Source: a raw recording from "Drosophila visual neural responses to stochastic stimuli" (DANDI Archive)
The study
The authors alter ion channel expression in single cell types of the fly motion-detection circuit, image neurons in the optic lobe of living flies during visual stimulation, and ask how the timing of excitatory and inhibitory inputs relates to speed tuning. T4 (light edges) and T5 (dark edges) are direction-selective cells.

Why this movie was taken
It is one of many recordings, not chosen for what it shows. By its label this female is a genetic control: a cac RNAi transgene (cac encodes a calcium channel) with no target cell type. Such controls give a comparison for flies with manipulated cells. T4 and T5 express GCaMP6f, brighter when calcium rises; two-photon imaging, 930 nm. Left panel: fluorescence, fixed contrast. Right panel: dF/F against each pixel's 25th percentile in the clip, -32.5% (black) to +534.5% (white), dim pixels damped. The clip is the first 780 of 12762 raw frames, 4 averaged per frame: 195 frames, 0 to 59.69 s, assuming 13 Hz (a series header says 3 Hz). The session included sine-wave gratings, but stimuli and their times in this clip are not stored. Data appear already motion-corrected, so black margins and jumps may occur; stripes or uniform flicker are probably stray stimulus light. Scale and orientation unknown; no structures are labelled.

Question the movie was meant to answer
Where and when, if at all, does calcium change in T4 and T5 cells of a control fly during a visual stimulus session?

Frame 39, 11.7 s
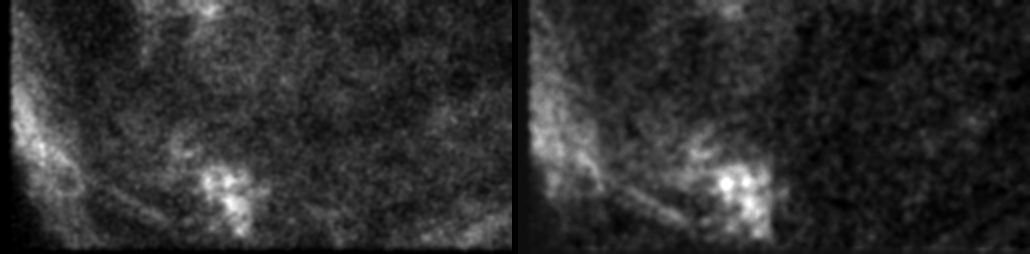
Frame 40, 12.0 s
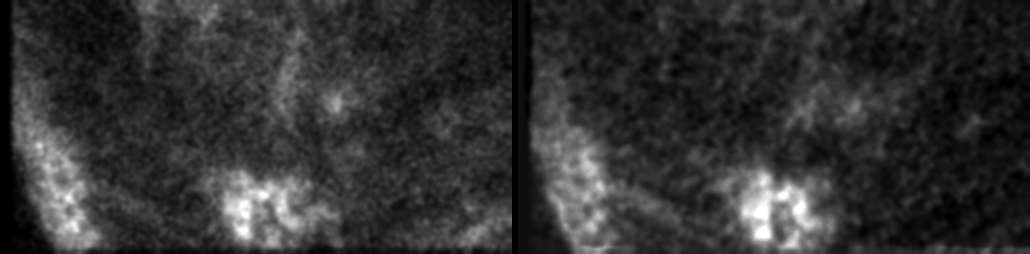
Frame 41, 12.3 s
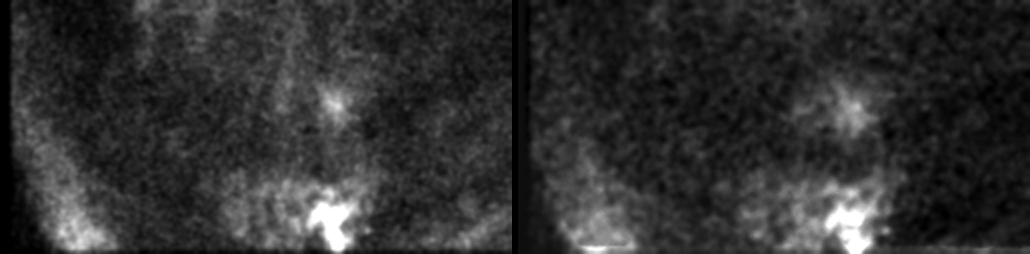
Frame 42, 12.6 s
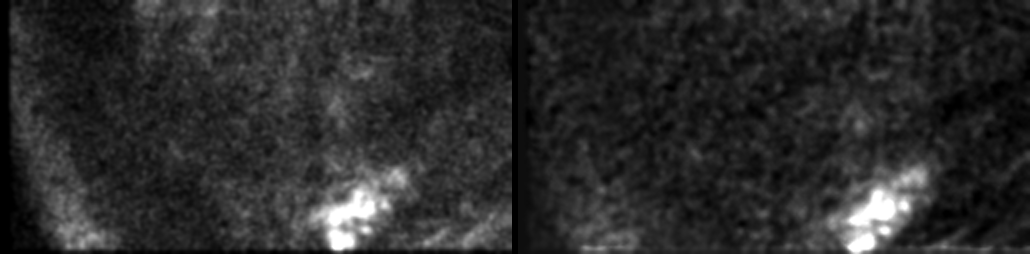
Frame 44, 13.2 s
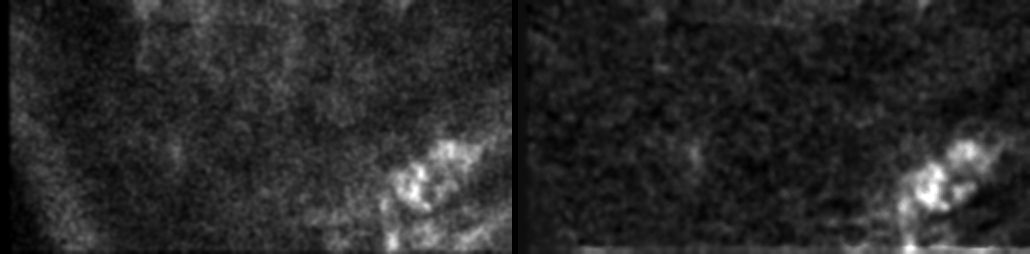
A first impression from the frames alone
Opposite waves use adjacent arcs, and same-direction waves share one arc. Both waves leaving the band (11.1-13.8 and 23.4-25.8 s) follow the lower arc. Both waves toward the band (33.2-35.4 and 45.2-47.7 s) follow an arc beside it with little overlap. Lobula plate layers with opposite preferred directions are known to be adjacent. The inference is that one unlabelled plane shows two opponent layers, each almost silent while the other is driven. That would give a within-fly measure of null-direction leak, useful for comparison with manipulated flies.

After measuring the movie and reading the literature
Opposite sweeps light neighbouring strips of fly brain
In this control fly, activity sweeping one way across the imaged tissue runs mainly along one curved strip and activity sweeping back runs along the strip beside it, as expected if motion-sensing cells preferring opposite directions end in adjacent layers, but one of the four sweeps also spills into the other strip.

T4 and T5 cells carry local motion signals to the lobula plate, where terminals preferring opposite directions end in adjacent layers. The first reader proposed that this unlabelled plane shows two such layers. The main picture holds, with one wave of four as an exception.

After registration, the waves leaving the left band run mainly along an outer arc and those returning along an inner arc. The ridges are 25 px apart, while the tissue moved 3 px or less. Three of four opposite pairs overlap less than chance and both same-direction pairs far more. A fifth wave at the clip's end also runs toward the band on the inner arc. The exception is W2, which spills onto the inner arc at the right, where it exceeds the outer arc (1.20 against 0.86).

Three other control flies burst at nearly the same frames, implying a timed stimulus. Over the four flies, 11 of 16 opposite pairs fall below chance: all 8 involving W1 but only 3 of 8 involving W2. Same-direction pairs exceed chance in 7 of 8. The complete pattern holds in two of four flies, this one and rec_15982669; in rec_15982201 and rec_15982236 W2 resembles a returning wave more than W1. Travel direction is as expected in 14 of 16 waves. Two further movies show no clear waves and test nothing.

The left strip, plausibly medulla layer 10 with T4 dendrites, responds more in W1 and W3 than in W2 and W4 in four of four flies. The simplest reading is two directions crossed with two contrasts, but the stimulus is not stored, so contrast, direction and layer identity are inferred.

Could the processing have made this? Averaging four frames blurs about 21 px along the arc but does not create an offset across it. Maximum maps raise the floor, and clipping lowers the W1 and W3 peaks; both bias leak ratios, not arc positions. The clip holds one or two waves per type, so variability between repeats is unknown. Focus drift is not favoured, since inactive tissue correlates equally across waves (0.83-0.86), but that test is uncalibrated.

The suggested null-direction leak measure is not secured: the W1 excess on the inner arc is small (0.63 against about 0.54 beyond it), and W2's is larger but of unknown origin. Such indices are already used.

The layout is long known, from Maisak et al. 2013 as reviewed in PMC7069908. The source paper could not be read; its abstract does not mention it. Only the W2 spill is left to examine, using stimulus times and all 12762 frames.

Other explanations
Tissue shift in plane (under 0.02): 25 px needed, 3 px or less measured.
Focus (z) change (about 0.05): no z-stack. Structure in pixels without waves correlates 0.83-0.86 between wave windows, no lower for opposite pairs (W1-W3 0.83) than same-direction (W1-W2 0.83, W3-W4 0.85), with windows matched at 8 frames. The test has no known focus change to calibrate it; registration quality dips to 0.72-0.8 at W1 and W3 peaks.
Contrast rather than direction separates the arcs (about 0.03): W1 and W3 share the strip response but not an arc; W3 and W4 share an arc. The reverse holds for W2 in rec_15982236, where W2-W4 is 0.38 and W1-W2 0.05, and rec_15982201 has W2-W3 0.40 above W1-W2 0.32.
One arc is lobula, not a lobula plate layer (about 0.05): the strip-associated (T4-like) waves W1 and W3 use both arcs, and T4 has no lobula arbor; identities unlabelled.
W2 spill: null response of T5, vertical-tuned layers, an oblique layer boundary or weak signal; not separable here.

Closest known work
Nearest opened: PMC7069908, a review describing Maisak et al. 2013: T4/T5 calcium imaging, one direction per lobula plate layer, adjacent layers opposite, T4 for ON and T5 for OFF edges. Same layout. Differs: labelled stimuli and layers there; none here. Left as new: nothing for the layout; at most the W2 spill.
PMC5582866 (opened): layer 1 front-to-back, layer 2 back-to-front; T4 dendrites in proximal medulla, T5 in lobula. Differs: apparent motion in single cells.
PMC5047565 (opened): cardinal gratings activate specific sublayers of T4/T5 terminals. Differs: diagonal motion.
PMC13211874 (opened): T4/T5 pixels grouped by contrast and layer A-D, with a direction-selectivity index from preferred and null responses, so the suggested leak measure is existing practice. Differs: C2/C3 feedback.
PMC5737883 (opened): layer-3 T4/T5 dendrites, reverse-phi. PMC3830704 (Maisak 2013) could not be opened.

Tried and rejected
My first draft called the observation confirmed and said W1's signal on the inner arc was no higher than beyond it; that comparison included a bright upper-centre spot. Without the spot there is a small excess, so the statement is withdrawn. Tissue shift rejected. Unsmoothed whole-field correlations were noisy and included margins; replaced by smoothed masks at five cut-offs. Those early correlations also showed W2-W3 above W1-W2 in rec_15982201 and W2-W4 highest in rec_15982236, against the simple pattern. First registration script failed. Source paper and Maisak 2013 not readable.

